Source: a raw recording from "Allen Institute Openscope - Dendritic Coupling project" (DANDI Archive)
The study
Awake head-fixed mice, free to run on a wheel, watch Gabor-patch sequences or natural movies whose learned patterns are sometimes violated. Two depths of visual cortex are imaged together to ask whether coupling between apical dendrites and cell bodies depends on how well input matches prediction.

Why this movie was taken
It is one recording of many, not chosen for what it shows, and may be uneventful. Male mouse 660986 (Rbp4-Cre;Camk2a-tTA;Ai93, 84 days), anteromedial visual area; GCaMP6f in layer 5 pyramidal neurons brightens when calcium rises. Left: nominal depth 23 µm, aimed at apical dendrites. Right: 363 µm, aimed at cell bodies. Contrast is fixed but set separately; a bright cell can ghost at the same spot in the other panel (crosstalk). Motion-corrected and denoised; 3 raw frames (11.2 Hz) averaged, about 0.27 s per frame, 0 to 42.55 s; a short excerpt. Scale not recorded. Movies: 'worms' reversed 0.8-9.8 s; 'Touch of Evil' forward then reversed 10.8-19.8 s; 'flower' reversed then forward 20.8-29.8 s; 'worms' reversed 30.8-39.8 s, then forward then reversed from 40.8 s; blank screen between. Mean running speed is 0 until about 25 s, then between -4 and 3 cm/s.

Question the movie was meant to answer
How does calcium activity in each plane vary over time, and does it relate to the movies, to running or to the other plane?

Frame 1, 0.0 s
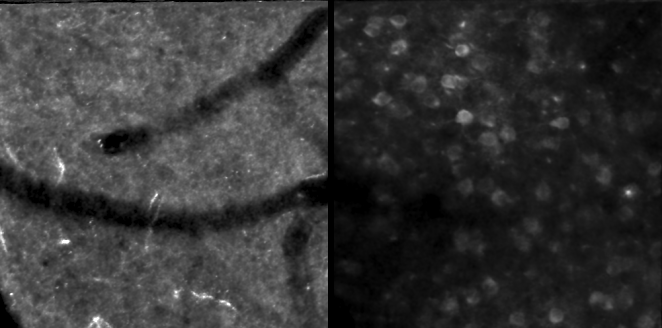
Layer 5 pyramidal neurons span these two planes: their cell bodies lie in the deep plane, and their apical dendrites climb to branch as tufts just under the pia. Many theories send feedforward input to the basal dendrites and feedback to the tuft, where calcium spikes can boost somatic firing. Mapping in medial secondary visual cortex found a less tidy split: primary visual cortex placed about 40% of its input on the tufts of thick-tufted cells (PMC9034780). The experiment asks whether soma–tuft coupling changes when learned movies run in an unexpected order. GCaMP6f reports calcium entering through voltage-gated and synaptic channels, so it follows spiking in somata and local or back-propagated events in dendrites.

The mouse is now still, facing a blank screen just before the first movie. In the superficial plane, densely packed fine processes merge into a grainy neuropil, with several thin bright segments that are probably dendrites or axons. Blood vessels cut through it as dark channels because blood carries no indicator. In the deep plane, scattered somata show cytoplasmic indicator, several as rings around a dimmer nucleus, and the dim band beneath the large surface vessel is probably its shadow.

A few somata and processes outshine their neighbours, but one frame cannot separate ongoing activity from high indicator expression, so this is only a baseline.

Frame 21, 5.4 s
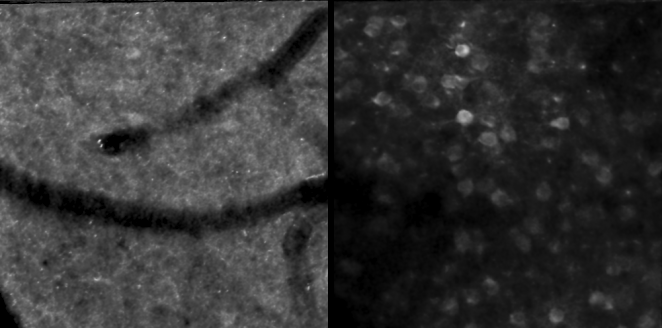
Layer 5 neurons fire sparsely and in turn during the reversed 'worms' movie, while the tufts fall quiet. The bright superficial branches seen at the start had lost two thirds of their signal by 0.3 s and were gone by 0.8 s, so they were active dendrites rather than simply strong expressers. Their scattered segments probably shared a calcium event in one or a few tufts, one that neither the movie nor running triggered. A compact spot in the deep plane, possibly an apical trunk in cross-section, decays in step with them, and a lower-right soma flares at 0.5 s, still in the blank.

During the movie, two somata flare by 2.7 s, another by 3.5 s and another by 4.5 s. Most are back near baseline within about a second, consistent with short spike bursts, but one decays to about a quarter of its peak and then rises again at 4.0–4.3 s, so it fired at least twice. Staggered onsets may reflect different preferred movie features, though one showing cannot exclude spontaneous firing.

Rounded superficial signals at matching positions are crosstalk. No long branch lights up with these somata, but their tufts may lie outside this plane.

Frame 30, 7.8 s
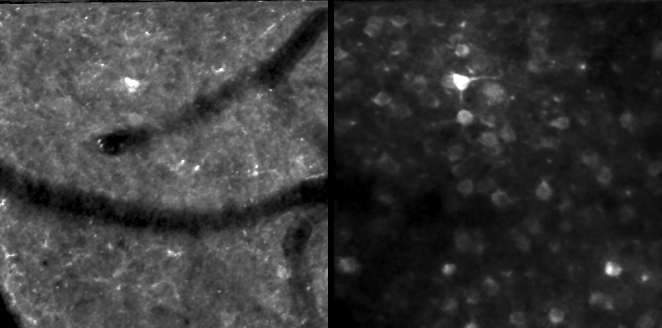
Layer 5 enters a cluster of activity late in the reversed 'worms' movie, and this time both planes take part. After little change until about 6.4 s, two lower-field somata are bright by 7.0 s. A pyramidal neuron in the upper group then climbs steeply to 7.8 s, filling its soma and proximal dendrites with signal. That strong rise probably reflects a spike burst, with back-propagating spikes opening calcium channels in the dendrites. A diffuse neighbour and several other somata join by 7.8 s.

In the superficial plane, a thin branch flares at 7.0 s and fades by 7.5 s, before scattered segments elsewhere light by 7.8 s. Unlike the compact patches matching active somata, which are crosstalk, these thin processes are probably real dendritic events. Their staggered timing suggests more than one event, not a single tuft firing as a whole.

A movie feature or arousal could drive both planes, but running cannot, as the mouse is still. No trunk links these branches to the active somata, so coupling within one cell remains unproven.

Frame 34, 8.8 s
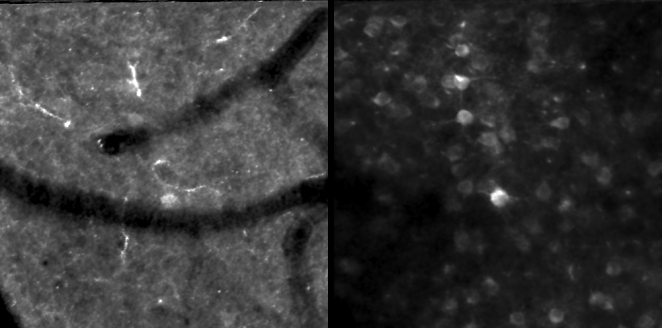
Layer 5 tufts fire together here in the same frame as a strong somatic event, the first branch-wide event whose onset the movie catches. The earlier cluster first winds down: the upper pyramidal neuron and its dendrites dim steadily from 7.8 s as calcium is cleared and unbinds from GCaMP6f, while the lower-field somata also fade. Two overlapping somata in the central group brighten briefly at 8.3 s, and the superficial branches stay quiet until 8.6 s.

At 8.8 s several thin branches on both sides of the large vessel light at once. Such a widespread, abrupt rise suggests a tuft-wide calcium spike or back-propagating burst in one or a few neurons, rather than scattered local inputs. Simultaneously, a central soma and its proximal dendrites flare, and a weaker soma nearby rises. Only the rounded superficial patch matching the central soma is crosstalk; the branches have no such shape there.

This is a candidate for soma–tuft coupling, but it is a single coincidence, no trunk joins the two, and 0.27 s frames cannot show which came first. The mouse is still, so running is not the trigger.

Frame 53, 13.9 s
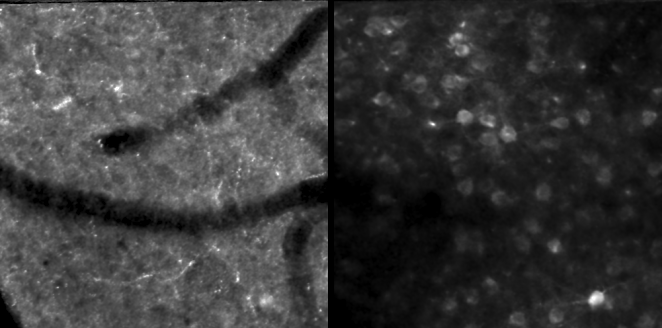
Layer 5 goes through a quiet spell and then fires as a broad, mixed population in both planes. The superficial branches from 8.8 s are back to baseline by 9.6 s, while the central soma stays bright and fades by 10.4 s. Thin dendrites may clear calcium faster, or the two signals may come from different cells. Neither plane responds widely at the start of 'Touch of Evil': the main response is one upper soma that brightens at 11.2 s and peaks at 11.5 s, with its crosstalk patch above. It is the pyramidal neuron that burst at 7.8 s, and its overlapping neighbour stays dark.

Between 13.1 and 13.9 s, a lower-field soma and its proximal dendrites flare, and several scattered somata rise more modestly. Superficially, branches different from those at 8.8 s light up, along with many puncta and a slightly brighter neuropil. This suggests several tufts or axons are active, not one tuft repeating. The rounded patch matching the flaring soma is crosstalk.

Coming about three seconds into the movie, this could reflect a visual feature or an internal arousal change, but not running. Coincidence across planes recurs, yet shared input could produce it without within-cell coupling.

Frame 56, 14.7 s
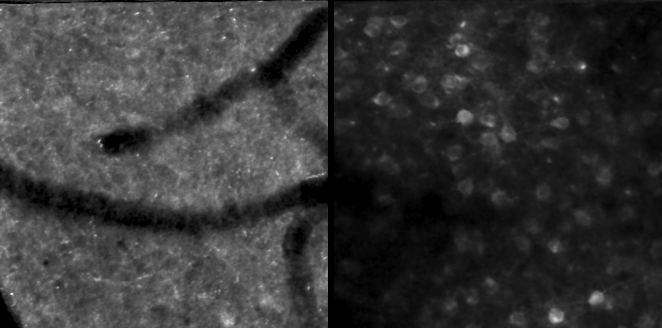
Layer 5's mixed burst ends, and the tufts shut off faster than the somata. The superficial branches and puncta dim sharply by 14.2 s and are mostly near baseline by 14.5 s, while the flaring lower-field soma fades more gradually and is still above its resting level at 14.7 s. Thin processes, with more membrane per volume, probably extrude calcium faster, though the signals may also come from different cells. A compact deep-plane spot near the central somata fades along with the branches; it could be an apical trunk in cross-section, but nothing here traces it to a tuft.

Two right-hand somata also fall back, while several upper and central ones stay bright, so the population does not switch off together. At 14.7 s a neighbouring lower-field soma flares abruptly, probably a fresh spike burst. Its only visible superficial counterpart is a rounded crosstalk patch, and no branches join it. Somatic firing can therefore occur without a visible tuft event, although its tuft may lie outside this plane.

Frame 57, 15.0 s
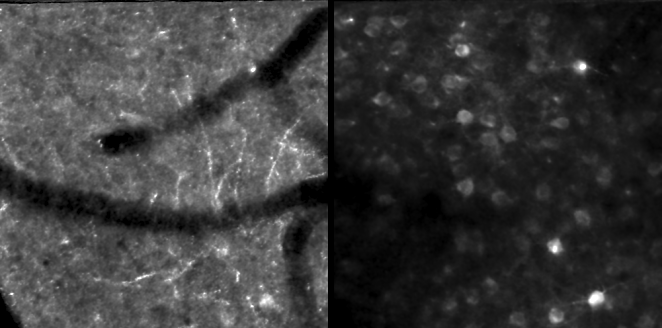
Layer 5 produces its strongest coincidence so far across the two planes, with long tuft branches and several deep structures rising together within a single 0.27 s frame. Superficially, beaded dendrites on both sides of the large vessel, only faintly visible at 14.7 s, light along much of their length. Two converge at the vessel's edge, as sister branches of one tuft might. Such an extended, abrupt rise fits tuft-wide calcium spikes or back-propagating bursts better than isolated synaptic inputs.

Some of these limbs are the ones that lit, about half as strongly, at 13.9 s, and the lower soma that flared then flares again now, with visible proximal dendrites. One tuft and one soma have therefore risen together twice, which makes within-cell coupling more likely than a single coincidence did. A second soma above it and a compact upper-right spot, smaller than a soma and possibly an apical trunk in cross-section, flare too, so other cells take part. The neighbouring lower soma that fired at 14.7 s already dims.

Compact superficial spots matching the deep ones are crosstalk; the long branches are not. The tuft shutdown was only a brief pause. Shared input could still explain the match, since no trunk links the planes. The mouse is still, and the clip probably has not yet reversed.

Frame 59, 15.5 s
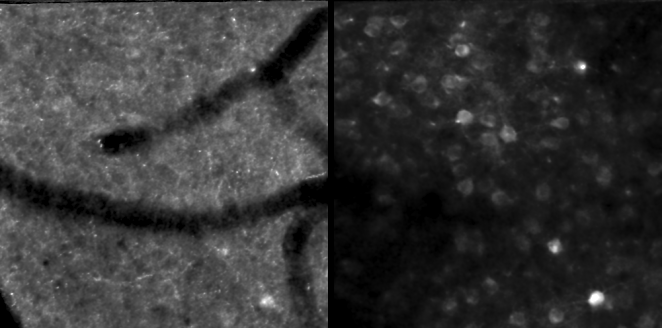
Layer 5's tufts end their shared event as abruptly as it began, while the strongest soma stays loaded with calcium. The long branches still carry about nine tenths of their peak at 15.3 s, then drop to a quarter by 15.5 s. Passive clearance after one brief influx should fall fastest at first, so calcium probably kept entering into the 15.3 s frame, although averaging and denoising could distort this shape. Nearly all branches on both sides of the vessel fade together, which suggests a common event or shared drive.

The lower soma loses only about a tenth of its signal as its proximal dendrites lose more than half, which supports faster clearance in thin processes within one cell. The second soma and the compact upper-right spot fade partly, while a central soma brightens slightly.

If the clip reverses halfway, near 15.3 s, this event began before the switch, so reversal did not trigger it, and no broad new response follows yet. The mouse remains still.

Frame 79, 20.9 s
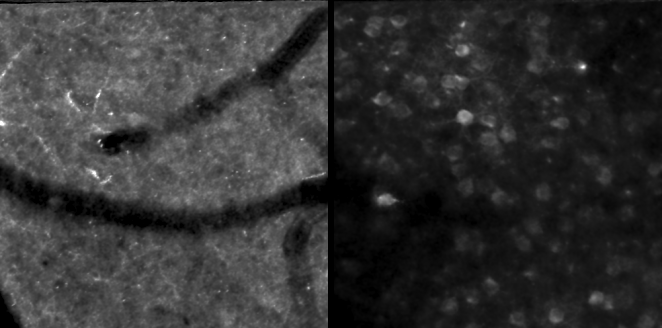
Layer 5 stays mostly quiet through the probable reversed half of 'Touch of Evil', so these frames give no sign of a broad response to reversal. The bright lower soma decays gradually from 15.5 s as its calcium clears. One central soma brightens at 18.7 s and fades over about the next second, with only its crosstalk patch above.

At 20.6 s several superficial branches light together, including a V-shaped pair, and stay lit at 20.9 s. In the deep plane, a previously faint soma in the vessel's shadow begins to rise in the same frame and is brightest at 20.9 s, with a short process. One branch cluster lies close to this soma's lateral position, although the V-shaped pair is about a third of the field away, so this is a candidate for within-cell coupling, but no trunk is visible. The rise starts during the blank before 'flower' begins at 20.8 s, so it is probably spontaneous rather than a response to the movie. Running is not involved.

The compact upper-right spot that lit with the tufts at 15.0 s also rebrightens at 20.6 s, consistent with an apical trunk serving a tuft event.

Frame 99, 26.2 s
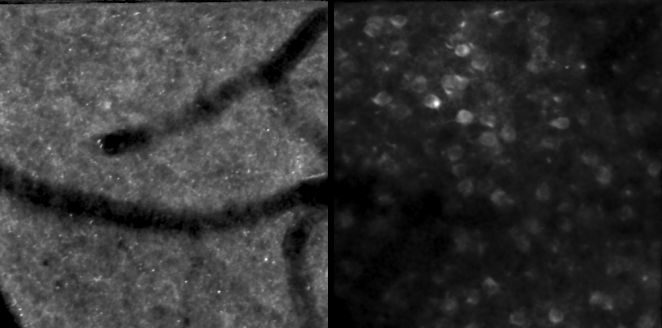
Layer 5 passes activity from cell to cell as reversed 'flower' begins. An overlapping pair of upper somata flares from 21.4 s, about 0.6 s after movie onset, and peaks at 21.7 s with proximal dendrites filled; both cells take part, so a visual response is possible. They are near baseline by 22.7 s. Their rounded superficial patch is crosstalk; otherwise only short segments light there. The right-hand cell of the pair, which also burst at 7.8 and 11.5 s, fires again at 23.5–24.1 s, so it is not tied to movie onset. The vessel-shadow soma outlasts the V-shaped branches, then fades.

At 24.4 s an upper branch tree lights, peaks at 24.6 s and is gone by about 25.2 s. Two bright crescents beside upper somata in the deep plane rise in the same frames to levels as high as a strong somatic flare, then decay more slowly. One limb of the tree ends close above one crescent, so these may be dendrites or partly sampled cells belonging to the tree. Their transient course argues against a lasting focal shift. The event precedes wheel movement, although pre-movement arousal is possible.

A nearby soma then brightens in steps from 24.9 to 26.2 s, across the probable reversal, but neither plane responds broadly.

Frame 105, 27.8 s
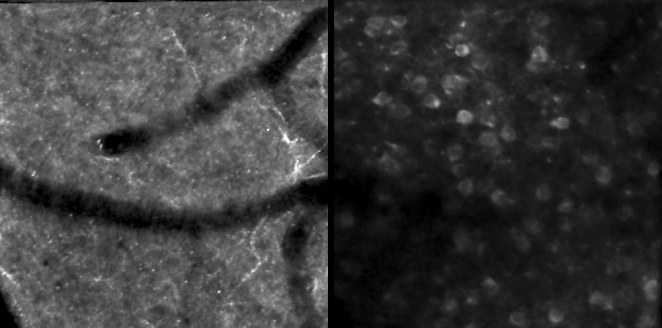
Layer 5 becomes more active as the wheel first moves, firing two separate events over a raised background. From 26.2 to 26.8 s the superficial neuropil brightens, and it is still higher at 27.8 s, as if many fine processes were more active, although a slight focal change could contribute. In other work, cholinergic axons in visual cortex signal movement state and acetylcholine enhances layer 5 responses (PMC11281783); nothing here reports that input.

From 26.5 to 26.8 s, branches at the left edge and beside the small vessel's tip light together with a left-edge soma and a short deep-plane process. The branches drop sharply by 27.0 s while the soma decays more slowly. They are another candidate for within-cell coupling, though no trunk is traced. An upper-right pyramidal neuron then flares at 26.8 s, peaks at 27.0 s and decays slowly, consistent with a spike burst. A soma below it rises and falls faster. The upper-right neuron's rounded superficial patch is crosstalk.

After a lull at 27.6 s, long branches ignite at 27.8 s, brightest where several meet at the right edge. A lower soma at the right edge of the deep plane rises in the same frame, modestly, and is a possible partner; other branches may belong to cells outside the deep field. The mouse probably sees forward 'flower', but that does not explain two brief, differently placed events by itself.

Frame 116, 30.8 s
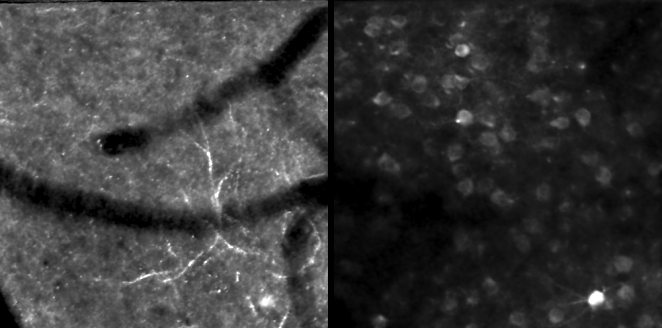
One layer 5 tuft lights again with the same soma, giving the clearest evidence yet for soma–tuft coupling. Thick limbs on both sides of the large vessel converge on one point at it, as primary branches would above an apical trunk. They include the limbs that lit at 13.9 and 15.0 s, and the lower-right soma that flared both times flares again. Both compartments are faintly raised at 30.2 s, jump at 30.5 s and are stronger at 30.8 s, with the soma's proximal dendrites filled. These limbs have not lit strongly without that soma, so chance pairing is unlikely. This fits a burst with back-propagation or a dendritic calcium spike, but order is unresolved, no trunk is traced, and the soma lies about a third of the field to one side, so an oblique trunk is a guess. Branches around the side vessel, dark in the earlier events, may belong to another cell.

Earlier, an upper soma starts at 28.1 s, peaks at 28.4 s and decays slowly. A left-hand soma beside the vessel's shadow and separate upper branches join at 28.6 s, and the branches are gone by 29.2 s. From 29.7 to 30.0 s other branches near the right edge light as a lower-right soma above the tuft's likely partner fires.

The jump falls in the blank, so 'worms' did not trigger it; movement remains possible.

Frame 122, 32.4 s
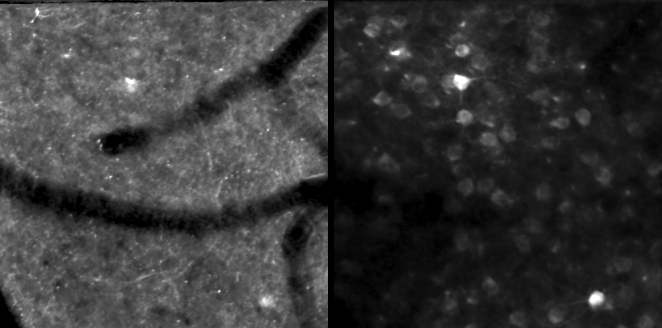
The tuft converging on the large vessel stays loaded with calcium for more than a second, then switches off. Its main limbs remain bright from 30.5 to 31.6 s, drop by 31.8 s and are faint by 32.4 s, suggesting repeated bursts or prolonged entry. The limb reaching up to the small vessel holds as long as the rest, so this tuft behaves as a unit, whereas branches around the side vessel fade by 31.3 s and probably belong to another cell. The lower-right soma still glows, having outlasted its dendrites.

At 31.0 s, branches at the left edge light directly above a compact deep-plane spot, and both fade by 31.6 s. This could be a trunk in cross-section beneath its tuft, a close positional match, although the same spot also brightened at 6.2 and 7.2 s without those branches.

An upper neuron then bursts from 31.6 s, peaking at 31.8 s with its dendrites filled; its superficial patch is crosstalk. It is the cell that fired within a second of the 10.8 and 20.8 s onsets, so it may respond to movie onset. It also burst at 7.8 and 23.8 s, away from any onset, and movement is now possible, so the link is loose.

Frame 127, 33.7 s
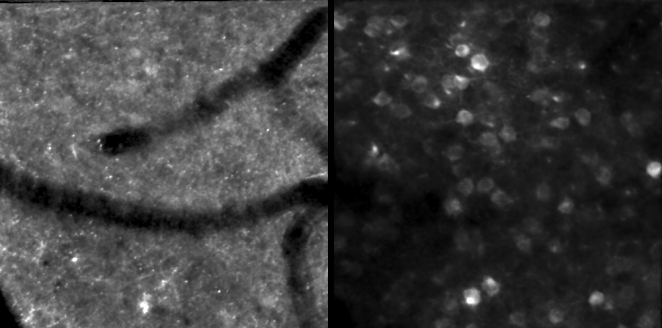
Layer 5 hands activity from fading cells to a new, staggered set of somata, and tuft firing returns with them. The upper neuron and lower-right soma decay gradually as calcium clears. A small branch tree near the superficial plane's upper edge lights at 32.4 s, peaks at 32.6 s and is gone by 33.2 s, in step with a second rise of an upper-left soma. That soma's earlier rise at 31.6 s came without the tree, so the pairing is only a candidate. Two upper- and mid-right somata rise at 32.9 s and peak near 33.2 s.

One member of a lower-field pair rises at 33.2 s, and both flare by 33.5 s as branches light around their superficial crosstalk patches and farther left. The nearby branches could be the pair's own tufts, but the more distant ones suggest other cells or shared drive. By 33.7 s one of the pair dims while the other stays bright, so their firing is not locked together, and an upper and a right-edge soma flare.

This burst comes 2.7 s into reversed 'worms'. The same pair was silent throughout the first showing, in which different lower-field cells fired about 6 s in, so movie content alone does not explain it; movement could contribute.

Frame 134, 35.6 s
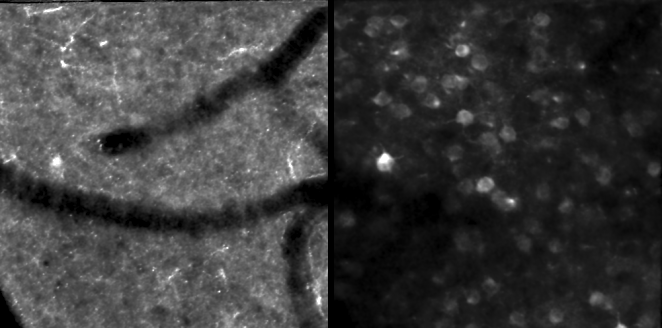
Layer 5 somata reach their broadest activity so far, pause, and then the tufts reignite. From 34.0 to 34.3 s the lower-field pair fades as two mid-lower somata and compact upper-right spots, possibly trunks, peak while earlier cells still glow. Few branches accompany them. The mid-lower soma that fired with the tufts at 15.0 s is one of them, so it can fire without that tuft. The deep plane is subdued at 34.8 s.

From 34.8 to 35.1 s branches light at the left edge and between the large vessel and the small vessel's tip. They overlap strongly with the branches of 26.8 s, and the left-edge soma that rose with them then rises with them again, which makes it their best candidate partner. A pyramidal soma beneath them flares only at 35.3 s, as they dim, and stays intense at 35.6 s with short dendrites filled. That one-frame delay could look like a tuft spike driving a burst, but this soma was silent at 26.8 s and fired at 28.9 s without these branches, so it is probably a separate cell. Its rounded superficial patch is crosstalk.

Other upper branches join by 35.3 s, then right and lower ones at 35.6 s alongside two central somata. Tufts were quiet at this point in the first 'worms' showing, so content alone is an insufficient explanation.

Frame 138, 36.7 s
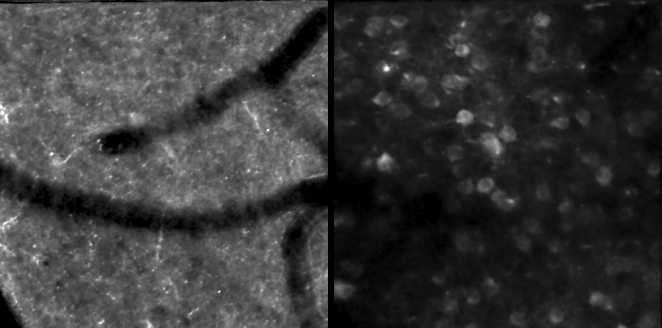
Layer 5 tufts relay activity from one group of branches to another, with only partial matching change in the somata. The upper branches and those beside the large vessel fade between 35.6 and 36.1 s, as a long process between the two vessels brightens. Its segment nearer the small vessel peaks only at 36.4 s, and both segments dim by 36.7 s. Dendritic spikes spread within milliseconds, so this stagger suggests separate local inputs or different branches, not one travelling spike. A central soma raised from 35.6 to 36.4 s overlaps the process in time, without any visible link.

From 36.4 s, left-edge branches and a bent branch near the small vessel's tip light up, while the intense soma beneath that branch keeps decaying without a rebound. The left-edge branches partly share territory with those of 35.1 s, yet the left-edge soma stays low this time, so either neighbouring tufts overlap here or part of the tuft can be active without a somatic burst.

A compact upper-left spot, perhaps a trunk, joins at 36.4 s; a central soma flares at 36.7 s under only a faint crosstalk patch. Tufts were quiet at this point in the first 'worms' showing.

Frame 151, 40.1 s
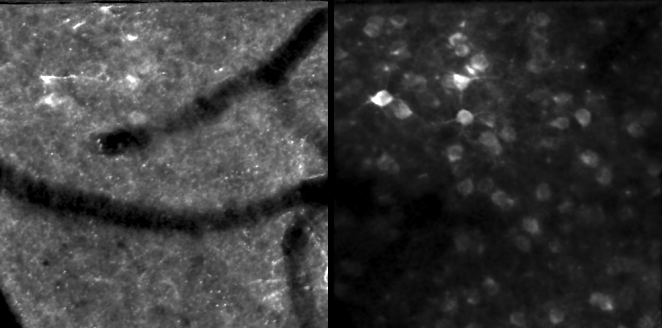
Layer 5 falls quiet late in reversed 'worms', then fires as a mixed population in both planes just after the screen goes blank. The central soma flaring at 36.7 s peaks at 36.9 s and decays, and the earlier branches are gone by 37.2 s. From 37.5 to 38.0 s new upper branches and one near the small vessel's tip light up, peaking at 37.7 s, as a short deep-plane process follows the same course almost beneath that last one. They could be tuft and oblique trunk, though no link is visible.

A different central soma flares at 38.0 s as these branches dim, peaks at 38.3 s and decays slowly while branches stay quiet. The same cell fired at 18.7 s during 'Touch of Evil', also without branches, so it needs neither this movie nor a visible tuft event.

An upper soma brightens at 39.3 s, still within the movie. By 40.1 s several upper somata flare, some with proximal dendrites filled, as a long branch and others light superficially, including branches around the side vessel. The rounded patches are crosstalk. Movie offset may contribute, but the first two offsets, when the mouse was still, brought no comparable burst, and movement remains possible.

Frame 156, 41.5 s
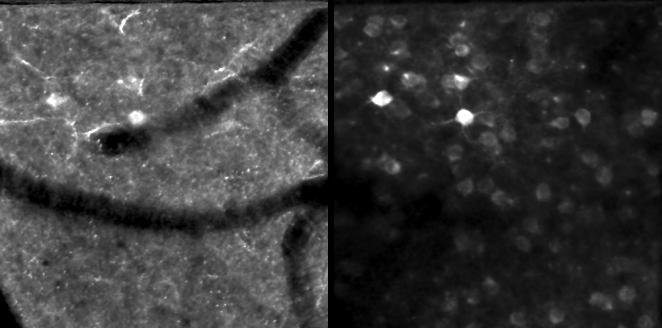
Layer 5 fires in quick relays around the onset of forward 'worms', and one neuron bursts twice in step with nearby tuft branches. Branches beside the right-hand side vessel peak at 40.4 s, still in the blank, and are mostly gone by 40.9 s. At 40.7 s a central soma flares as branches light near the small vessel's tip. Soma and branches both dim by 41.2 s, then brighten together at 41.5 s. This repeated match fits within-cell coupling, but support is weak: the same soma burst at 18.7 and 38.3 s while these branches were dark, and they lit faintly at 26.8 and 35.1 s while it was silent. No trunk is traced and the rounded patch beside the tip is crosstalk.

A soma just beside the one that burst at 35.3 s flares from 40.4 to 40.9 s and is decaying at 41.5 s, so it does not follow the second tip event. The bright left soma stays elevated and strengthens again by 40.9–41.2 s, suggesting renewed firing.

At 41.5 s branches light widely across the upper field, while only a few other somata rise. Coming 0.7 s after onset, this could be visual, but earlier onsets brought no such tuft response, and movement remains possible.

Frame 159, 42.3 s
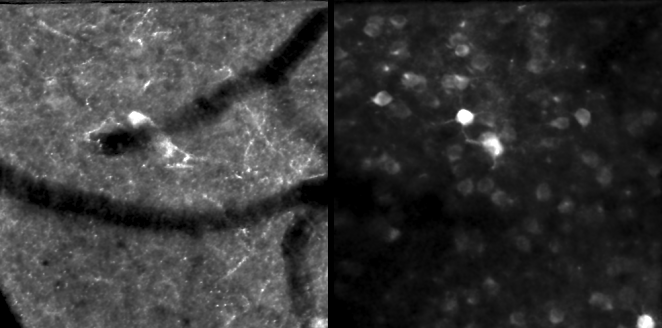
Layer 5 firing passes from the tip and upper tufts to new cells about a second into forward 'worms'. The central soma strengthens to 41.7 s with its dendrites filled and stays intense at 42.3 s, while the nearby tip branches dim, as expected if thin processes clear calcium faster. The upper branches that lit at 41.5–41.7 s lose more than half their signal by 42.0 s, but other upper segments brighten then and are still lit at 42.3 s, so the upper field hands activity on rather than switching off.

At 41.7 s branches light on both sides of the right-hand side vessel. The corner soma close beneath the outermost branch is still dim then, flares at 42.0 s and strengthens as that branch fades. A one-frame lead would fit a tuft spike helping to drive a burst, but somatic calcium also rises more slowly than dendritic calcium in these cells in primary visual cortex (PMC6974354). Branches here have also lit, more weakly, without that soma, so separate cells are just as likely.

A neighbour of the central soma flares from 42.0 to 42.3 s with its proximal dendrites. The diffuse patch above it is crosstalk, but the thin branches extending beyond it are probably real. Its process overlaps the central soma's dendrite, which does not show a connection. Visual drive and movement both remain possible.

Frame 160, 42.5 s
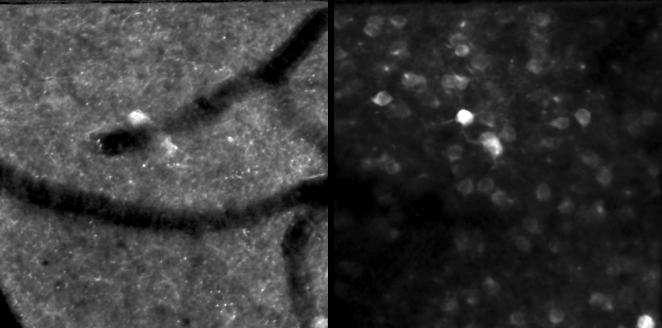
Layer 5 tufts switch off across the superficial plane within one 0.27 s frame, while the somata stay loaded with calcium. The thin branches beside the small vessel's tip, those near the right-hand side vessel and the upper segments still lit at 42.3 s all drop to faint traces together, so the input or spiking that fed them probably stopped at about the same time.

The central soma and the corner soma remain intense, and the central soma's neighbour dims only modestly as its proximal process fades. The rounded superficial patches persist with these somata while the branches vanish, which supports reading the patches as crosstalk and the branches as real dendrites. The central soma's patch weakens, hinting at decay that saturation hides in the deep plane.

The clip ends with repeated soma–tuft coincidences, one of them the same limbs and soma at 13.9, 15.0 and 30.5 s, but with no traced trunk and no activity consistently tied to the movies.

